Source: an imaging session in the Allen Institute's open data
# A change of grating quiets most inhibitory cells in upper visual cortex

A full-screen pattern of stripes that suddenly turns by 90° ought to recruit inhibition in visual cortex. In this mouse it did so only briefly, and detectably in only a minority of cells. Then three quarters of the inhibitory neurons imaged in the top 300 µm became less active. They reached a low point after about two seconds and crept back up while the stripes stood still, until the next change knocked them down again. Their summed activity formed a sawtooth, riding on larger swings that followed the animal's movement.

A similar cycle has been described in one class of interneuron in mice trained for weeks. Here it involved most of the imaged inhibitory population, at the first stage of training, in an animal that gave no sign of collecting its rewards. The same cells also distinguished gratings of identical orientation. When the mouse held still, they sometimes answered a change by ringing together at 3.5 Hz.

## The cells and the experiment

Cortical inhibition comes from several families of neurons. Parvalbumin (PV) cells inhibit the bodies of excitatory cells, and somatostatin (SST) cells inhibit their dendrites. VIP cells mainly inhibit SST cells and are inhibited by them in return. Further types populate layer 1, just under the surface. A fall in the activity of some interneurons can therefore be the work of others.

This six-month-old male mouse carried the calcium indicator jGCaMP8s in inhibitory neurons of all families, with nothing to mark which was which. Eight planes of primary visual cortex, from 26 to 303 µm deep, were each imaged about 11 times a second. They held 532 cell bodies, after removing 30 that were probably seen in two planes. Activity is given as ΔF/F, the percentage by which a cell's fluorescence exceeds its baseline, and differences are given in percentage points. The neuropil, the mesh of labelled axons and dendrites between the cells, provides a second, pooled signal.

The mouse stood on a wheel for 15 minutes in front of a static grating. Every 6 to 12 seconds the grating turned by a right angle, 119 times in all, and a free drop of water followed about 0.1 s later. There were four gratings: 0° and 180° share one orientation, and 90° and 270° share the other.

The sensor registered just one lick in the whole session. Either the mouse did not drink or the sensor missed it. Since every change came with water and a valve opening, "the change" below means that whole event.

## Three quarters of the cells are suppressed

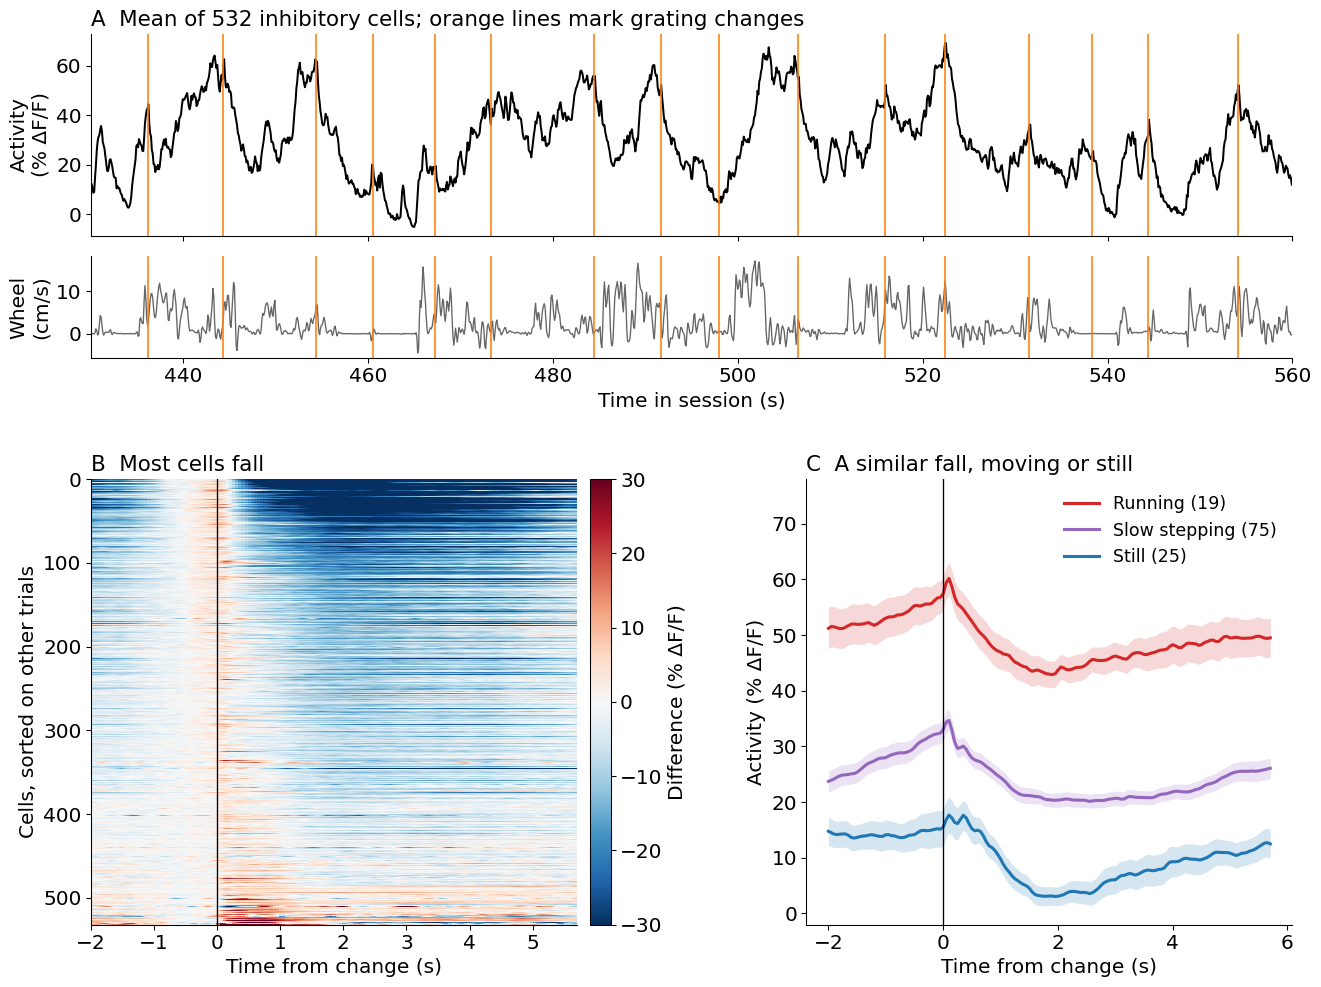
*A: a stretch in which the sawtooth is especially clear. B: every cell's response, ordered using one half of the trials and shown for the other half. C: the population mean, grouped by movement around the time of the change, with numbers of changes in brackets. Shading in all figures is the standard error across trials.*

One to three seconds after a change, 410 of the 532 cells (77%) were reliably less active than in the second before it. Only 24 (5%) were more active. The population mean fell from 31% to 21% ΔF/F, and it fell on 96 of the 119 changes. Each cell had its own characteristic response size, which repeated closely between independent halves of the trials (correlation 0.94).

One grating was an exception. Changes to the 90° grating produced the largest fall, about 16 points, and the 30 changes away from it produced no net fall at all. Leaving any of the other three lowered activity by 12 to 13 points.

The cells were not simply reporting that the mouse had stopped. Wheel speed averaged 3.8 cm/s before a change and 4.2 cm/s after it. Activity fell by 9.7 points when the mouse was still around the change, by 9.1 when it stepped slowly and by 10.1 when it ran. It even fell, by 5 points, when the mouse sped up. Nor did the cell bodies merely borrow the dimming of the neuropil around them: with that signal subtracted in full, 363 cells remained suppressed.

Other work offers a partial explanation. High-contrast gratings drive SST cells and suppress many VIP cells (Millman et al., 2020). In a survey of identified types, drifting gratings also suppressed a small family called Sncg cells, but predominantly excited the other families (Bugeon et al., 2022). A figure of 77% seems too large for VIP and Sncg cells alone.

The comparison is different here, because the baseline is an old grating and not a blank screen. One plausible mechanism is that a fresh grating recruits a small set of strongly inhibiting cells, which quiet other interneurons and also the excitatory cells that drive them. In cortical networks stabilised by inhibition, extra drive to inhibitory cells can lower their overall firing in this way (Sanzeni et al., 2020). Excitatory cells were not recorded, so this remains a guess.

## Movement sets the level from which the cells fall

The largest influence on these cells was the animal's own movement. Activity rose with wheel movement in 493 cells (93%) and fell with it in four. Just before a change the population stood at 14% ΔF/F in the still mouse and 55% in the running mouse, a gap four times the size of the response to the change. Movement predicted 54% of the variance of the population mean in held-out stretches, whereas time since the last change predicted about 6%.

Movement also accounted for the cells that seemed to ignore the screen. Only 35 cells (7%) showed no average response at any stage of the first three seconds. Of these, 34 followed movement, and 19 still distinguished among the gratings. No detected cell was indifferent to everything, although the weakest effects could include some neuropil signal.

Running is known to raise the activity of VIP, SST and PV cells alike during visual stimulation (Pakan et al., 2016). Arousal signals such as acetylcholine are a likely source. Movement and the change pulled the same cells in opposite directions: 94% of the suppressed cells also rose with movement. Pupil size was not available, so a shift in arousal without movement could still contribute to the fall.

## The climb back sets the size of the next response

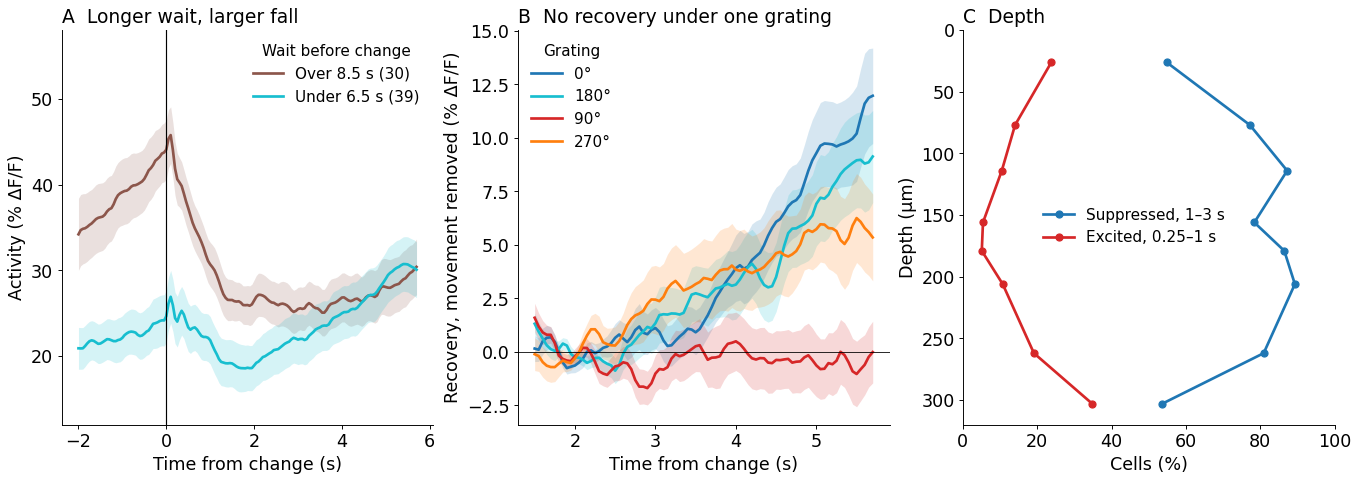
*A: population activity around changes that followed long and short waits. B: recovery from the low point under each grating, with the effect of movement removed. C: the share of cells suppressed and excited at each depth.*

Between the second and fifth seconds of a grating, the population recovered about 5 points, and it tended to keep rising during longer waits. This gave the circuit a simple dependence on its history. After waits shorter than 6.5 s, a change took activity from 23% to 20% ΔF/F. After waits longer than 8.5 s, it took activity from 41% to 27%. The longer wait produced a fall more than four times as large, and the effect survived allowing for movement.

The wait mattered through the level the cells had reached. Once that level was known, its duration added nothing detectable. Changes arriving at the highest third of activity levels removed 18 points, whereas equally high activity did not fall at moments without a change. Those arriving at the lowest third produced no fall, but prevented the rise of about 7 points that otherwise followed. The change thus acts as a partial reset.

In trained mice, VIP cells ramp up between familiar images and are suppressed when the next one appears, whereas novel images excite them (Garrett et al., 2020). Such a ramp could express expectation. Here, though, it depended on the picture, although all four gratings predicted the same reward on the same schedule. With movement allowed for, the cells recovered 5.5 to 9.5 points under three gratings and not at all under the 90° grating (p = 0.002 for a difference among gratings; p = 0.07 without that allowance). That helps explain why leaving the 90° grating produced no fall.

The simpler mechanism is adaptation. A motionless image would gradually lose its grip on the visual pathway, and the suppression it imposes would wear off. One result complicates this. On the 25 trials when the mouse stayed still during the recovery period itself, raw activity did not climb. It did so only relative to the decline expected after earlier movement, so the recovery may need some background drive to show itself.

The cycle also changed over the session. Between 0.25 and 1 s, the first ten changes raised the population by 6 points, whereas later ones lowered it by 3. The slow fall after those first ten averaged only 2 points. The climb did not grow, measuring 6.1, 6.4 and 4.0 points in successive thirds of the session, but it started later: the low point moved from 1.7 s in the first third to about 3.5 s in the last. Growing familiarity, learned timing or waning alertness could each contribute.

## Excitation is brief, and lingers most at the top and bottom

Excitation came first and was short. The inhibitory neuropil brightened by about 5% within a tenth of a second of the change and was back at its starting level by about 0.2 s. Its peak preceded the water, so the burst is almost certainly visual. Among cell bodies, 137 (26%), spread over all depths, joined this burst, or 93 under the strictest neuropil subtraction. Of the 137, 78 went on to be suppressed.

Excitation in the rest of the first second depended on depth (panel C above). It appeared in 24% of cells at 26 µm, in layer 1, in only 5% at 156 and 179 µm, and in 35% at 303 µm. Suppression had the opposite profile. It affected 83% of cells between 77 and 262 µm, but only 55% in the top plane and 54% in the bottom one. That last figure is uncertain, because the deepest cells were the hardest to separate from neuropil: it ranges from about a third with full subtraction to nine in ten with none. Their excitation appeared either way.

This arrangement fits known anatomy. Thalamic axons end densely in layer 4, near the deepest plane, and also reach layer 1, while VIP cells are concentrated in layers 2 and 3 between them. The excited cells are candidates for the source of the suppression, but their connections are unknown.

The two phases aged differently. In the cells that carried the burst, it shrank from 9.1 points in the first third of the session to 5.3 in the last. The slow fall did not weaken, going from 7.8 to 10.3 points. That argues against the burst alone setting the depth of the suppression.

## Parallel gratings are different stimuli to these cells

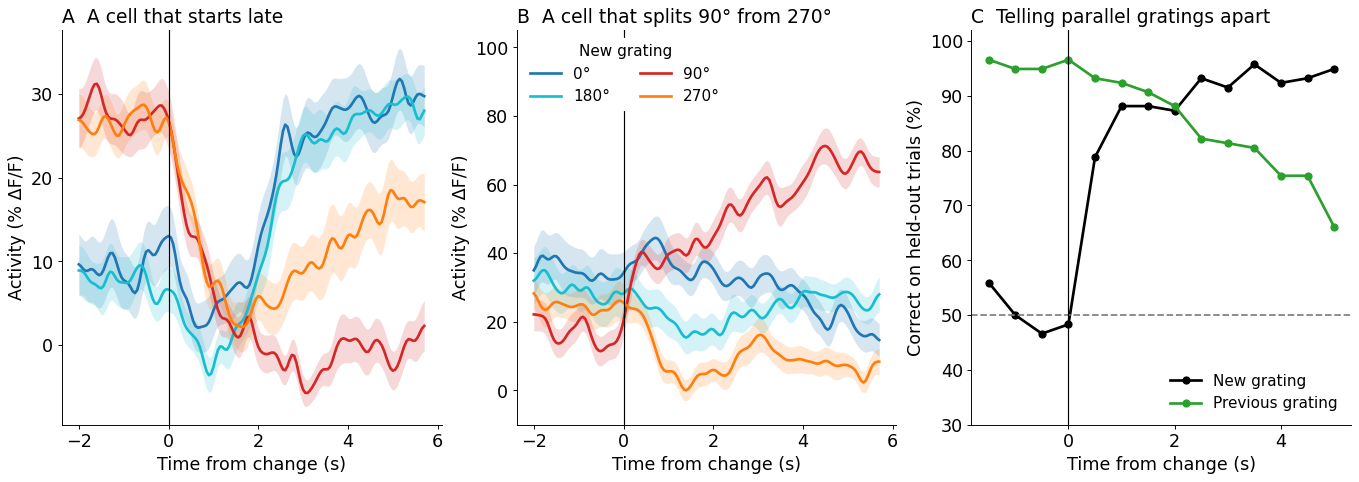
*A and B: two strongly selective cells, at 262 and 179 µm. C: how well the population distinguishes the two gratings that share an orientation, for the grating that arrives at time zero and the one that leaves. Chance is 50%.*

Beneath the shared fall, 215 cells (40%) held different levels of activity for different gratings, and about three in five did once movement was allowed for. Their selectivity was sustained and could be slow to appear. The cell in panel A stayed low for well over a second before rising to its preferred orientation. About five seconds after a change, the population identified which of the four gratings was on screen in 95% of held-out trials, against 25% by chance. Wheel movement could not identify the grating at all.

Unexpectedly, orientation was not the main distinction. Only 67 cells separated the two orientations, whereas 177 separated 90° from 270°, and 53 separated 0° from 180°. The population told 90° from 270° on every held-out trial, and 0° from 180° on about nine in ten. The preference was lopsided: 150 of the 177 cells were more active under 270°.

Turning a static grating through half a circle leaves its orientation unchanged, but can move its bright and dark bars. The cells were therefore probably sensitive to where the bars fell. A patch of cortex 400 µm wide views a limited part of the screen, so a broad dark or bright bar could bias many of its cells in the same direction. This could also explain why recovery failed under one grating. The displayed images and eye position were not available to confirm it.

The departed grating left a trace too. Three to four seconds after it vanished, the population still revealed whether it had been 90° or 270° on 90% of trials, and 0° or 180° on 69%. This is weak evidence for memory. The trace was mostly a fading copy of the earlier pattern. When slow calcium decay was discounted, those scores dropped to 61% and 49%. Lingering calcium probably explains most of it.

## In the still mouse, a change can make the circuit ring

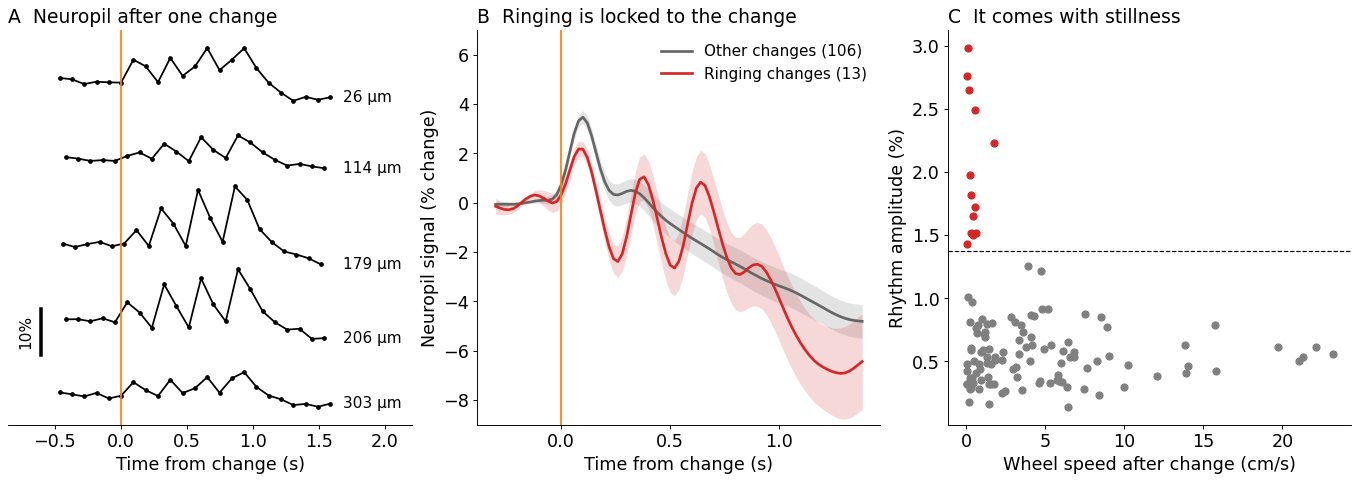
*A: one strong episode, seen at five depths. B: average neuropil signal on changes with and without ringing; smoothing lowers the first peak. C: rhythm strength against wheel speed in the following second. Only 1% of periods between changes exceed the dashed line.*

On 13 of the 119 changes, the first burst was followed by two or three more. The rhythm ran at 3.5 Hz, ranging only from 3.2 to 3.9 Hz across episodes, and lasted about a second. Its peaks came at nearly the same times on each occasion, and it extended from layer 1 to the deepest plane. It was clearest in the neuropil, but 69 cell bodies followed it even after full neuropil subtraction. These were commonest at 179 and 206 µm, where they made up about a quarter of cells.

The circuit rang after 12 of the 38 changes that were followed by stillness, and after only one of the other 81. That makes shaking from locomotion an unlikely cause. About half of the episodes followed a change to the 270° grating. Ringing may also have become more common with time, from 2 of 17 still trials in the first half of the session to 10 of 21 in the second. The slow suppression did not need it and was just as large on the other trials.

Electrical recordings have found visually evoked 3–5 Hz oscillations in mouse visual cortex (Einstein et al., 2017), and familiar stimuli promote a similar rhythm (Gao et al., 2021). The ringing here is probably the same phenomenon, perhaps a loop between thalamus and cortex that resonates when movement-related drive is withdrawn. An increase could reflect growing familiarity or declining alertness. Thirteen episodes cannot separate the two.

## The cells rose when the last grating ended

If the grating holds these cells down, removing it should release them. The session offered two tests, about 20 s before the first grating and 20 s after the last, when the screen was presumably blank.

Only the second supported the idea. Activity rose from 41% to 64% ΔF/F within seconds of the last grating ending, even though the wheel slowed from 3.8 to 1.0 cm/s. Of the 410 cells suppressed by changes, 311 rose at that moment. Only 8 of the 24 cells with lasting excitation did so. At the start, by contrast, the population had already drifted down from 23% to 10% before any grating appeared. The first grating then drove it up, to 32% in its first second, much as the earliest changes did.

These are single events, and jumps as large as the final one occasionally happened during the gratings. The cells most suppressed by a change were also only slightly more likely to be those most released by the blank screen. The two effects may overlap without being the same process.

## What this adds up to

In this one mouse, movement raised nearly the whole upper-layer inhibitory population, and a change of grating usually lowered most of it for several seconds. The remaining activity of many cells reported which image was present. One reading is that many of these interneurons are most active when the animal is aroused and visual drive is weak or stale. A ramp before a stimulus and a drop after it did not need weeks of training, although the first minutes of exposure may have shaped them. Whether excitatory cells end up less inhibited or more depends on whom the quieted cells contact, which this session cannot show.

